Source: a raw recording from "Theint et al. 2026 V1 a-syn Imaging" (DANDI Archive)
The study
Lewy body dementias involve alpha-synuclein aggregates in cortical neurons and impaired visual perception. Thy1-jRGECO1a mice were injected in primary visual cortex (V1) with alpha-synuclein pre-formed fibrils, which seed aggregates, or a control solution, then imaged awake through a cranial window over the following months.

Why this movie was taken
It is one of many recordings made to compare spontaneous and visually evoked activity. Mouse 342, head-fixed before a black screen, 5 months after injection; the file does not say which injection. Two-photon imaging of upper-layer V1, 200 µm deep. jRGECO1a brightens when neurons and their processes fire; it does not report aggregates. Left: fluorescence. Right: rise above each pixel's 30th percentile in this clip, 0% (black) to +60% (white), smoothed, with dim pixels damped; faint flickering grain is photon noise. No stimulus events are given. The clip is 59.6 s, 150 frames 0.4 s apart, each averaging 4 raw frames (10 Hz), excerpted from 3000, so fast events are blurred. Pixels are 1.1 µm. Frames are rigidly aligned; motion in depth and bleaching are uncorrected. Contrast is fixed within this movie but differs between movies; the picture may be rotated or mirrored.

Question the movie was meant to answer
What spontaneous activity do neurons in this V1 field show, as part of asking whether cortical alpha-synuclein pathology affects it?

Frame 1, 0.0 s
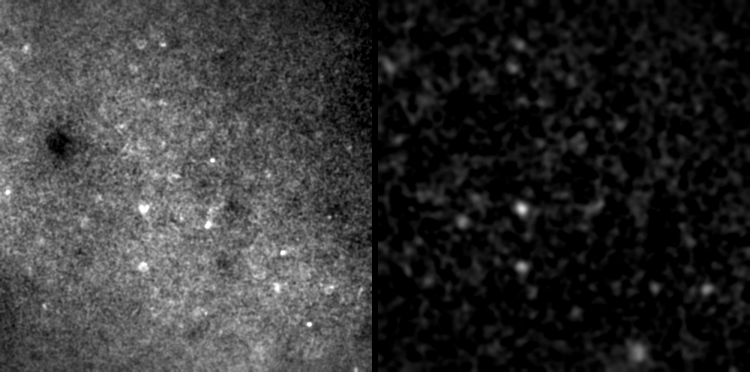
This is layer 2/3 of visual cortex in an awake mouse, where pyramidal neurons sit in a dense felt of dendrites and axons. Thy1 drives jRGECO1a mainly in excitatory neurons. When a neuron spikes, voltage-gated channels admit calcium, the sensor binds it and brightens, and the signal fades over some hundreds of milliseconds as calcium is pumped out. With only a black screen ahead, firing should come mostly from recurrent cortical activity, thalamic input and behavioural state such as arousal. The experiment asks whether seeded alpha-synuclein pathology alters this activity; this mouse's injection is unknown, and one clip cannot settle it.

At this moment the network is mostly quiet. A few isolated sites stand above their own baseline, most strongly a compact cell-sized one left of centre, with weaker ones below and beside it and a broader one near the lower edge. These are probably somata or thick dendrites with raised calcium, already active when the clip opens. Several of the brightest points in the fluorescence show no rise, so their brightness is resting signal, perhaps sensor trapped in lysosomes or lipofuscin. The diffuse glow is probably labelled neuropil, and the round dark gap a blood vessel, which carries no sensor.

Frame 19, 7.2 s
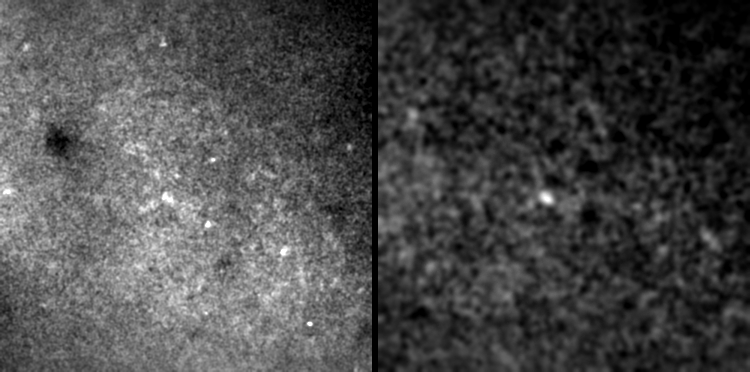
The upper-layer network fires sparsely, with different cells taking brief turns, and input to the neuropil arrives in short field-wide pulses. The sites active at the start have fallen back to near baseline by 1.2 s, as expected when spiking stops and calcium is cleared. At 1.6 and 2.0 s the neuropil rises by about 6% on average, and two cell-sized sites fire strongly in turn, one toward the vessel side and then one left of centre. The central one stays raised to 2.4 s and is up again at 3.6 s with a close pair nearer the vessel, during a second neuropil rise. Another lights up at 4.8 s, the field is quiet at 6.0 s, and a strong compact site is active now. These lie tens of micrometres apart, so they are probably separate neurons, perhaps driven by shared local input; nothing here shows activity passing from one to the next.

The rise at 7.2 s is the largest so far, about 10% on average and strongest in the neuropil toward the vessel side and below. Many axons and dendrites are probably active together, as arousal or locomotion can cause in awake V1. The fine structure of the tissue keeps its place and sharpness, so brain movement explains little of it.

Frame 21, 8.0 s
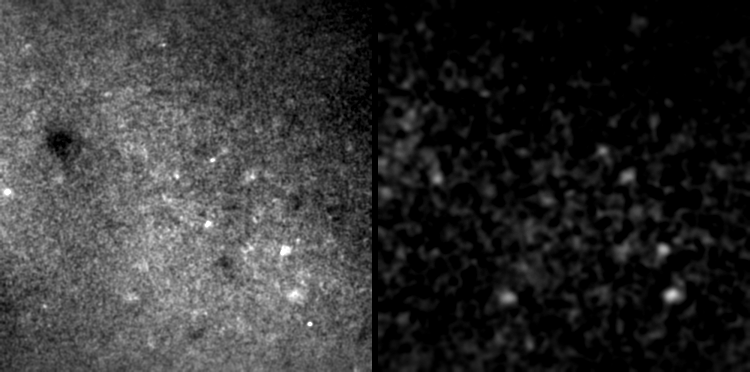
The active set of neurons turns over within less than a second, while the widespread neuropil rise subsides. The strong compact site holds its signal at 7.6 s and is close to baseline at 8.0 s, a steep fall that fits the end of a short burst: in Thy1-jRGECO1a mice the signal halves in about 0.11-0.18 s (PMC6181368). Two other cell-sized sites, far apart in the lower field, are raised at 7.6 s and still at 8.0 s. One appears at 7.6 s, while the other was already weakly active at 6.8 and 7.2 s, so it probably spikes for longer. Weaker sites join below the vessel and on the far side of the field. They overlap in time without an ordered spread, so shared input or a change in arousal probably recruits them, though coincidence is possible.

The neuropil rise fades over about 0.8 s and lingers weakly near the vessel, as a brief bout of distributed input would. The vessel gap and the tissue's fine structure do not change beyond their usual scatter, so both the fading and the turnover are probably activity.

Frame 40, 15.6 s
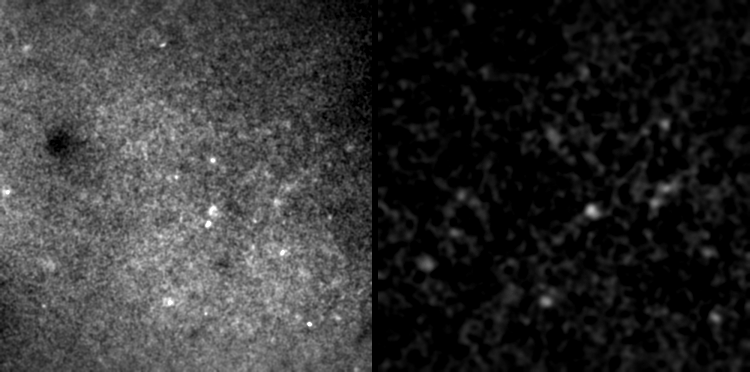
The network passes from a lull into a broadly shared active episode of about two and a half seconds, then returns to sparse firing. Nearly all sites have fallen to baseline by 9.2 s and only a few are active at 10.4 s. By 12.0 s the neuropil is raised across much of the field, though hardly around the vessel, and several cell-sized sites are bright, one very strongly, as a burst of spikes would produce. That cell is weaker at 12.4 s and quiet by 12.8 s. At 13.2 s the neuropil is still up and others are active, including one about 20 µm from a site bright at 12.0 s. By 14.4 s the episode is over.

Shared recurrent input or arousal probably raises excitability while different neurons fire in turn. The uneven spread of the neuropil rise fits input that reaches part of the tissue more strongly than the rest. At 15.6 s a few sites are active again, with a faint oblique streak that may be a dendrite.

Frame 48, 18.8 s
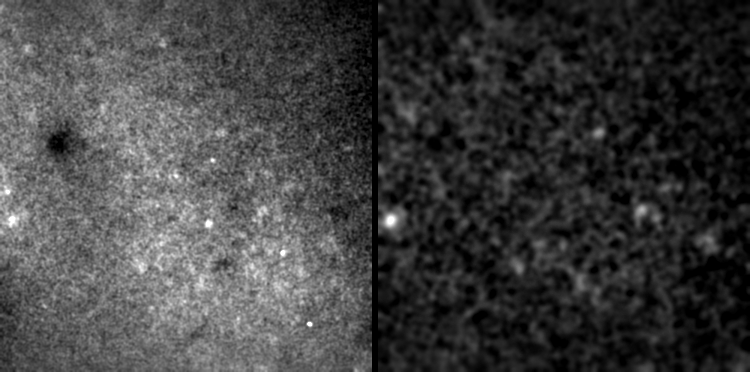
The network completes another cycle, from sparse firing through near silence to renewed activity. The strongest site of 15.6 s, beside a fixed bright point, is weaker at 16.0 s and gone by 16.8 s, as calcium clearance would produce once spiking stops. The oblique streak fades with it. A weak neuropil rise at 16.0 and 16.8 s gives way to near silence at 17.2 and 17.6 s, probably a dip in shared excitatory drive.

At 18.4 s one compact site and a diffuse patch near the vessel become active. By 18.8 s that site has fallen while a cell-sized one at the field's edge, quiet 0.4 s earlier, is very bright, probably a neuron starting a burst. Weaker sites and the neuropil rise with it, so this cell may have joined a shared increase in input or arousal.

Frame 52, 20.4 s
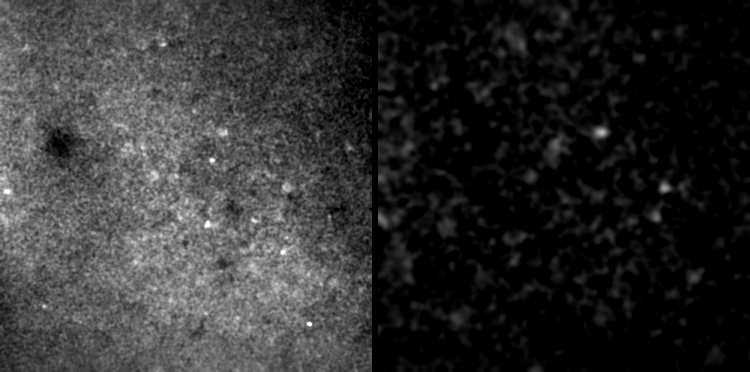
The network runs through an active episode of about a second and a half and then drops sharply into quiet. The edge neuron that I read as starting a burst at 18.8 s has lost about two thirds of its signal by 19.2 s, so its firing was brief. Another cell-sized site, among the fixed bright points in the lower field, stays raised from 18.8 to 19.6 s, as sustained or repeated spiking would produce. Others take short turns: two sites beyond the vessel are bright at 19.2 s, two central sites about 30 µm apart peak at 19.2 and 20.0 s, and a site weakly active at 18.8 s becomes the strongest at 20.0 s, then fades. The central site of 19.2 s is the one active at 2.0 s, so the same neuron is recruited again.

By 20.4 s the neuropil has fallen across most of the field and only a few sites remain. Shared excitatory drive probably subsides, as in the earlier lulls. The fine structure stays in focus, so movement explains little of the drop.

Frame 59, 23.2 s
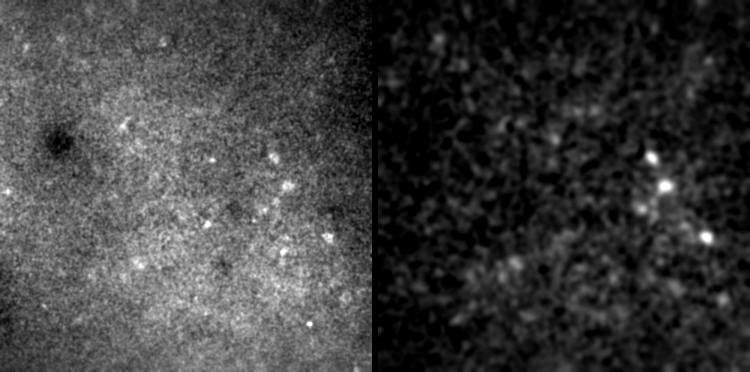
The network climbs out of its lull in two steps: a few neurons firing in turn, then a cluster becoming active together. One cell-sized site, beside those bright in the lower field earlier, stays above baseline in every frame shown from 20.4 s, moderate at first and strongest at 23.2 s. jRGECO1a decays too quickly for a single burst to explain this, so the neuron probably spikes repeatedly. A site below it peaks at 21.2 s and falls by 21.6 s, and one nearer the vessel is active at 22.4 and 22.8 s, then fades.

At 23.2 s two more sites, about 35 and 70 µm from the persistent one, jump to strong signal, a third nearby rises less, and the neuropil rises, mostly in the lower field. Shared local input or recurrent excitation probably recruits these cells; a spread between them cannot be resolved at this frame interval. Fine structure matches the rest of the clip least well in this frame, so a slight depth shift may add to the diffuse rise, but explains the strong local signals poorly.

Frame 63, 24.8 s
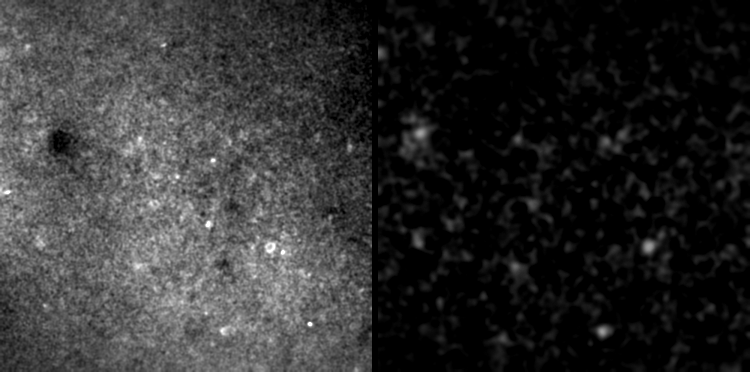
The cluster's firing breaks up, but the shared neuropil drive peaks before the network falls quiet again. Of the three strong sites, two hold their signal to 23.6 s while the outer one begins to fade; by 24.0 s it is gone and the others are weak, as calcium clearance after a burst would produce. In that same frame the neuropil reaches its highest level of the episode, about 9% above baseline and spread over the whole field, so its input is probably wider than the local cluster. Firing meanwhile shifts to other sites, including one beside the cluster that was raised at 23.2 s and also active at 18.8-19.6 s, and the central site of 19.2 s. A faint curved streak leads toward the cluster-side site at 24.0 s, possibly a dendrite. A lower-field site toward the vessel side stays raised until 24.4 s, suggesting longer spiking.

By 24.8 s the neuropil drops below baseline, probably as shared drive subsides, yet a ring-shaped cell near a fixed bright point is now active. The ring fits a soma whose nucleus largely excludes sensor, and it is faintly visible in the resting tissue, so firing rather than a change of depth probably lights it up.

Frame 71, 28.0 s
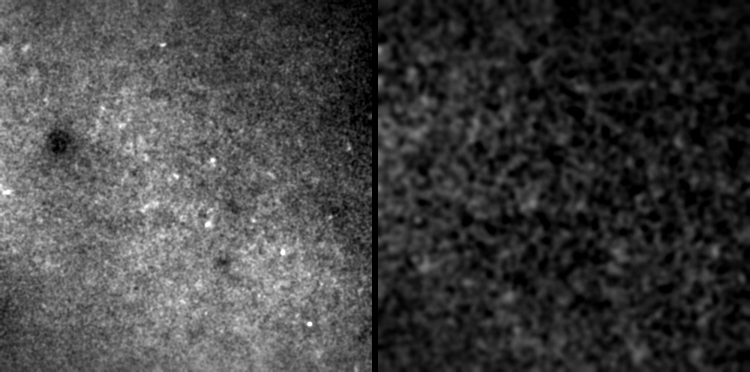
The network fires one short burst of cell activity, falls quiet, then enters a diffuse rise with few distinct cells active. At 25.2 s a central neuron, the same one active at 19.2 and 24.0 s, jumps from weak to the strongest signal in the field, as a burst of spikes would produce, with weaker sites beside and above it. By 26.0 s it is much dimmer, but weak signal lingers there past 26.8 s, far longer than one burst should last, so it probably keeps spiking at a low rate. Other cells are then active in the lower field. The ring-shaped soma is bright to 25.2 s and gone by 26.0 s, as expected when its firing ends.

After the lull at 26.4 and 26.8 s, the neuropil rises from 27.6 s and broadly by 28.0 s, to about 7% above baseline and most strongly toward the vessel side. Distributed axonal and dendritic input probably causes this, perhaps with arousal. The tissue's fine structure stays sharp and in place, so brain movement is an unlikely source.

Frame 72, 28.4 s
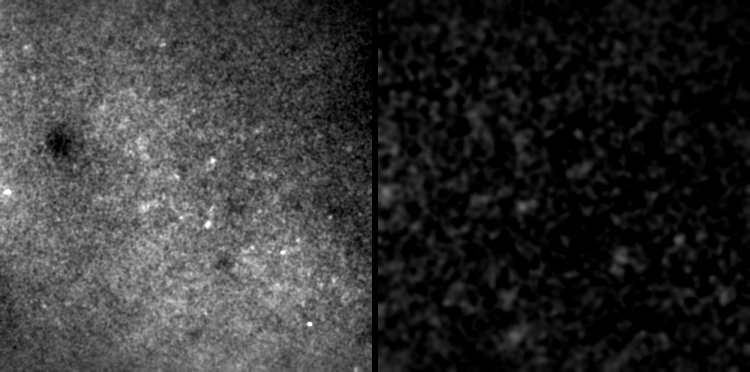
The diffuse neuropil activity collapses within 0.4 s, and the network returns to sparse, weak firing. The rise was strongest toward the vessel side at 28.0 s, and most of it is gone there and across the rest of the field by 28.4 s, from about 7% to 1% above baseline. Distributed input to these axons and dendrites has probably stopped and their calcium is being cleared; in Thy1-jRGECO1a mice the signal halves in about 0.11-0.18 s (PMC6181368), so a loss this complete in one frame needs no other cause. No neuron begins a strong burst, so the brief rise recruited few cells visibly at this depth. A weak compact signal left of centre remains, about 10 µm from one at 28.0 s; it lies where a neuron was active when the clip opened, so it is probably that neighbour. A few faint sites in the lower field could be modest firing.

The fine structure looks the same before and after the collapse, so movement in depth explains little of it. This is the clearest case so far of neuropil activity without matching strong firing in the cells in view.

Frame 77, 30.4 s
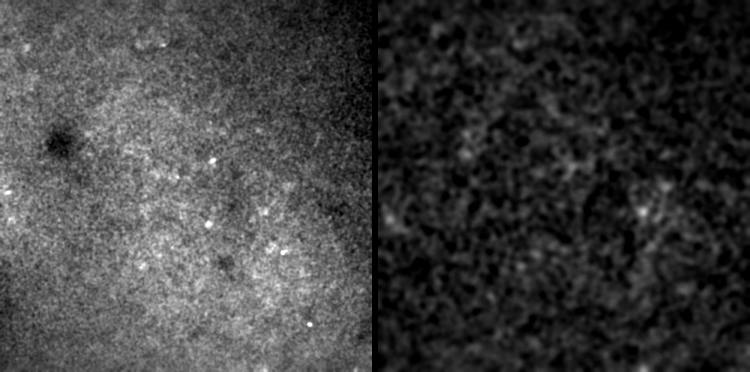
Neurons return to brief, scattered firing, and neuropil signal pulses twice. After near silence at 28.8 s, a compact site at the lower edge becomes active at 29.2 s and has mostly faded by 29.6 s. By then two strong cell-sized sites have appeared in the corner beyond the vessel, with a central site far from them and a weaker rounded one tens of micrometres from it. Their shared onset fits common input to spatially separated neurons better than local spread. Only one of the corner sites clearly remains at 30.0 s, so it probably fired longer or more strongly.

The neuropil rises weakly at 29.6 s, falls almost to nothing in the lower field by 30.0 s, and rises broadly again at 30.4 s, as another site becomes active in the lower field. Fluctuating shared drive would do this: in Thy1-jRGECO1a mice the signal halves in about 0.11-0.18 s (PMC6181368), fast enough for a brief pulse to vanish within one frame. The tissue's fine structure changes little, so movement is a poorer explanation.

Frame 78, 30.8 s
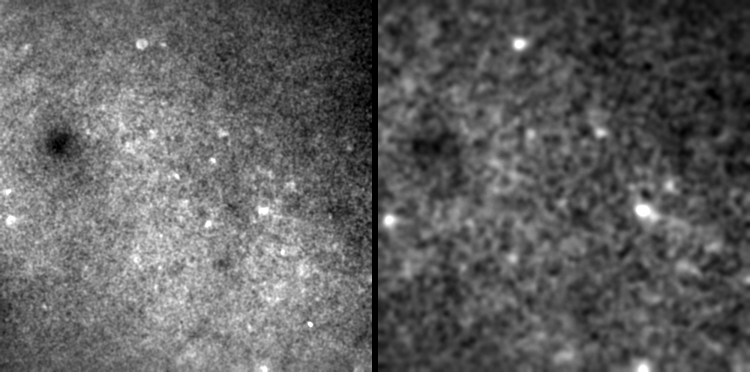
The network enters by far its most broadly shared active episode so far: within 0.4 s the neuropil brightens across the whole field, to about 19% above baseline, almost twice the earlier peak, and several separated neurons become strongly active. The lower-field site and the ones at the vessel-side and lower edges were already raised at 30.4 s and are now intense, so their firing probably builds. The lower-field site is the one active at 18.8-19.6 and 24.0 s. A round soma with a brighter rim in the upper field, also active at 20.0 s, joins them. Some of these cells lie hundreds of micrometres apart, so shared recurrent input or arousal probably recruits them; spread from one to another cannot be resolved at this interval.

The rise is similar in every part of the field, and the vessel, which carries no sensor, stays dark amid it, as expected if labelled processes supply the signal. In other V1 recordings neuropil fluctuations are coherent over at least 200 µm (PMC5519560). Thy1-jRGECO1a lines express more strongly in layer 5 than layer 2/3 (PMC6181368), so apical dendrites of deeper cells may contribute. Fine structure stays in place, so a depth shift is unlikely to have produced a rise this large.

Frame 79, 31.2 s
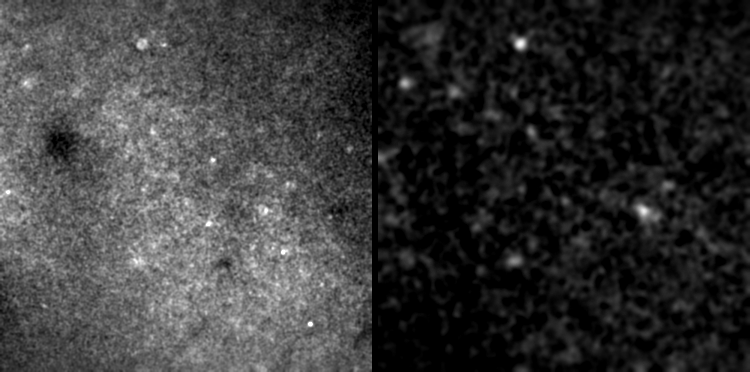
The broad activity collapses within 0.4 s, leaving a few neurons raised above a quieter neuropil. The round soma in the upper field stays as far above its surroundings as before, and so does the strong lower-field neuron. In Thy1-jRGECO1a mice the signal halves in about 0.11-0.18 s (PMC6181368), so both cells must keep spiking after the shared drive has gone. A weaker lower-field site also persists, and a compact site near the vessel becomes active with a fainter neighbour, so firing again shifts between cells as the diffuse signal falls.

The intense site at the vessel-side edge and the one at the lower edge are essentially gone, and the neuropil has dropped from about 19% to 3% above baseline. Losses this complete are expected at that decay rate once spiking stops, so these two cells probably fired only with the episode. The vessel gap looks slightly broader here, so a small movement could add to the fall, but the cells that stay bright show that most of the tissue remains in view.

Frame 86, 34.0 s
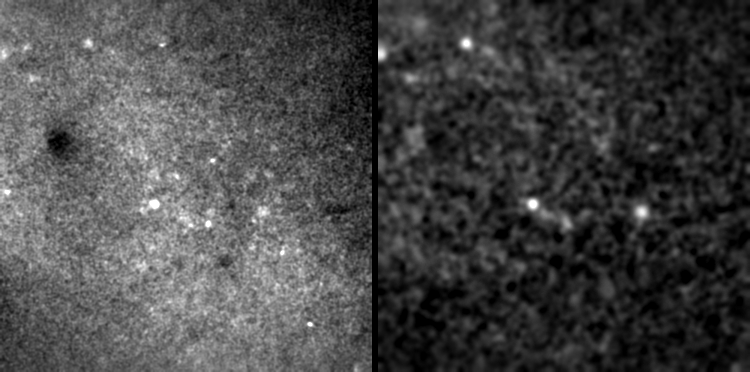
The network sinks into near silence for more than a second, then several separated neurons become active together within 0.4 s. At 31.6 s only the strong lower-field neuron is clearly raised, and by 32.0 s it is nearly at baseline, as calcium clearance after firing would produce. The upper soma almost vanishes at 31.6 s and returns weakly at 32.0 s; the simplest reading is a pause and renewed spiking, although fine structure matches slightly less well in these frames, so a small focus change could have hidden it. From 31.6 to 32.8 s the field lies 2-3% below its usual baseline, probably because shared drive is withdrawn after the large episode.

Neuropil recovers weakly from 33.2 s, then rises broadly at 34.0 s, to about 9% and most strongly around the vessel. A central site becomes intense, with a faint streak toward a weaker patch that may be its dendrite. The lower-field neuron reactivates, and two sites beyond the vessel join. The central site is the neuron that fired at 25.2 s, and the sites beyond the vessel were active at 19.2 s, so these neurons are recruited repeatedly. Shared recurrent input or arousal probably recruits them.

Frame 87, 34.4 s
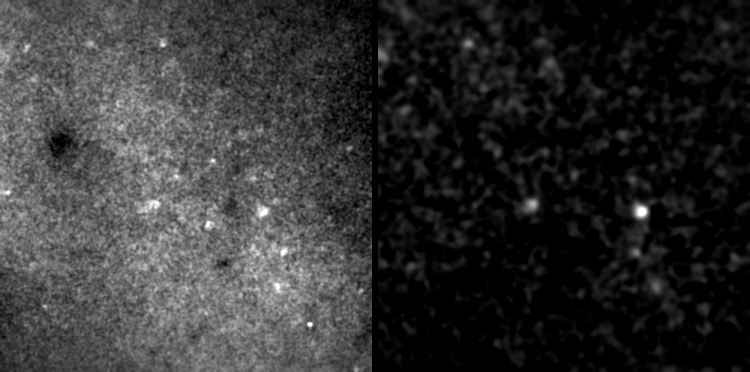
The shared episode breaks up within 0.4 s, but the lower-field neuron reactivated at 34.0 s becomes brighter still as most other sites fade. Its calcium is rising against the general fall, so it probably keeps spiking, and general tissue brightness cannot explain it. Two weaker sites below it are now raised too, perhaps modest firing in neighbours or parts of the same cell's processes.

The central site falls from intense to moderate, as calcium clearance after a short burst could produce. Its streak and the patch beyond disappear with it, which is compatible with a dendrite of the same cell but does not prove it. Of the two sites beyond the vessel, both are now weak.

The neuropil drops from about 9% above baseline to almost nothing, most completely in the lower field. The sensor in this line can clear that fast, so a pulse of shared drive that has simply ended is enough to explain it.

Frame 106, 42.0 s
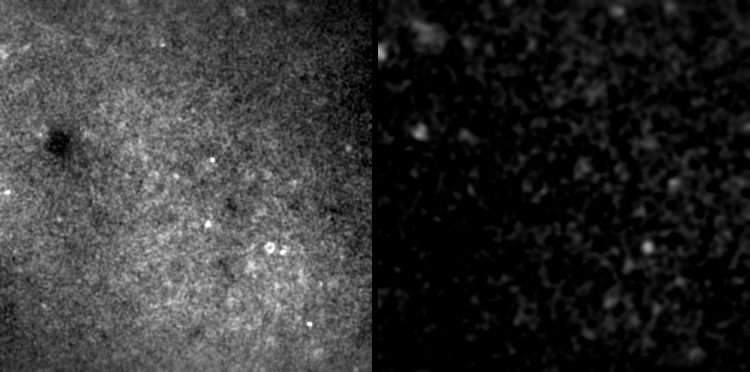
Neurons keep firing in short, shifting groups, with one clear lull and several repeated bursts by the same cells. At 35.6 s the strong lower-field neuron has dimmed while at least seven other cell-sized sites are raised, in a central row and a lower-field cluster, with a modest neuropil rise. This resembles shared drive reaching a different subset. By 36.8 s the cluster is quiet, but a central site is still active and the lower-field neuron is rising again; it reaches intense signal at 37.2 s, joined by the round upper soma of 30.8 s, and fades by 38.4 s.

Near silence at 38.0 s gives way by 39.2 and 39.6 s to a broad neuropil rise and one intense central-lower neuron. That neuron falls to baseline at 40.0 s and is intense again at 40.4 s, so it fires two separate bursts 0.8 s apart; it is still weakly raised at 40.8 s. The lower-field neuron of 37.2 s then fires strongly at 41.2 and 41.6 s, the latter with a field-wide neuropil rise.

At 42.0 s activity is sparse again, lowest in the vessel-side lower field. The ring-shaped soma of 24.8 s, also raised at 35.6 s, is active, so the same neuron is recruited a third time.

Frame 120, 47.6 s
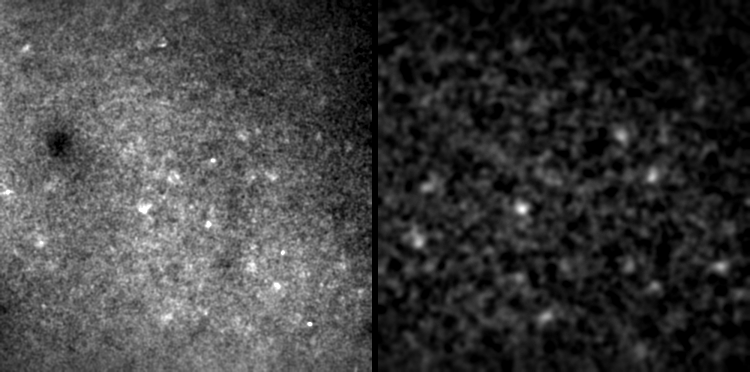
A small group of neurons fires strongly, brief field-wide pulses follow with few strong cells, then a broader, weak episode begins. At 42.8 s a lower-field neuron, weakly raised at 42.0 s, is intense, with three other compact sites active up to about 200 µm away. The ring-shaped soma stays raised beside it, so it probably keeps spiking. Neuropil rises mainly in a patch near this pair, by about 6%, while the vessel side stays silent, so input there is probably local rather than a field-wide change in arousal. At 43.6 s the pattern reverses: the neuropil rises most around the vessel, with one strong site beyond it. By 44.0 s most of these signals are gone, as calcium clearance allows.

A weaker neuropil rise passes at 45.2 s, and through 46.8 s only weak sites appear, including a faint return of the intense neuron at 45.6 s. A central neuron, active when the clip opened, begins to fire by 47.2 s while the neuropil is still low. At 47.6 s neuropil rises modestly across the field and separated sites join: the central one is strongest, and two active at 42.8 s return more weakly, so some neurons are recruited repeatedly. Fine structure stays sharp, favouring shared drive.

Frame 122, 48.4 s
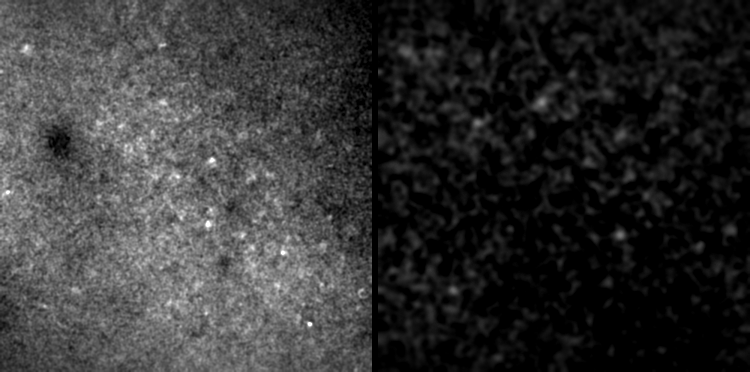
The modest shared episode breaks up within 0.4 s, and by 48.4 s the network is close to silent. At 48.0 s most of the separated sites have faded, including the strong central one, while a cell in the upper field that was moderately raised at 47.6 s becomes the strongest. Its calcium rises as its neighbours' falls, so it probably fires a little later or longer; by 48.4 s it too is almost gone, and another site in the upper field, tens of micrometres away, is weakly active. A weak site in the vessel-side lower field appears at 48.0 s and persists, perhaps modest firing.

The neuropil falls in two steps and most completely in the lower field, leaving a faint residue higher up, as waning shared drive would. The central site drops from strong to almost nothing in 0.4 s, which the sensor in this line allows once spiking stops. Fine structure is as sharp at 48.0 and 48.4 s as at 47.6 s, so movement in depth explains little of the fall.

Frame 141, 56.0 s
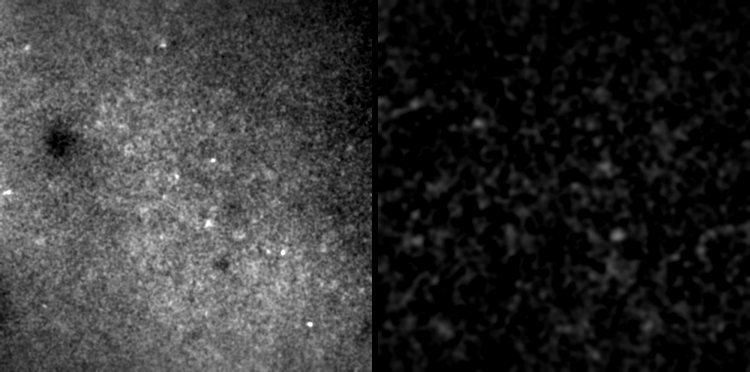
The network alternates between near silence and small, changing groups of active neurons, with weaker shared episodes than at 30.8 s. After a lull at 49.6 s, three widely separated cell-sized sites are raised at 50.8 s, while neuropil rises mainly in the vessel-side lower field, by about 8% against 2% elsewhere, so shared input probably reaches only part of the tissue. The upper site, the brightest, is the one weakly active at 48.4 s, nearly 100 µm from the strongest cell of 48.0 s, so it is a separate neuron that fires again. At 51.2 s a lower-field neuron becomes the strongest as the first group fades.

By 52.0 s these signals have cleared and the round, rimmed soma of 30.8 s near the upper edge is active. At 53.6 and 54.0 s neuropil rises broadly but weakly, with one elongated central-lower patch at the position of the neuron that fired twice near 40 s; by 54.8 s it has collapsed and other sites are active.

At 56.0 s the field is nearly quiet. A weak site recurs at that patch, also raised at 48.4 s, and a faint curved streak is probably a neurite. The vessel gap broadens and fine structure matches a little less well, so a small depth shift may contribute to the quiet or reveal the streak.

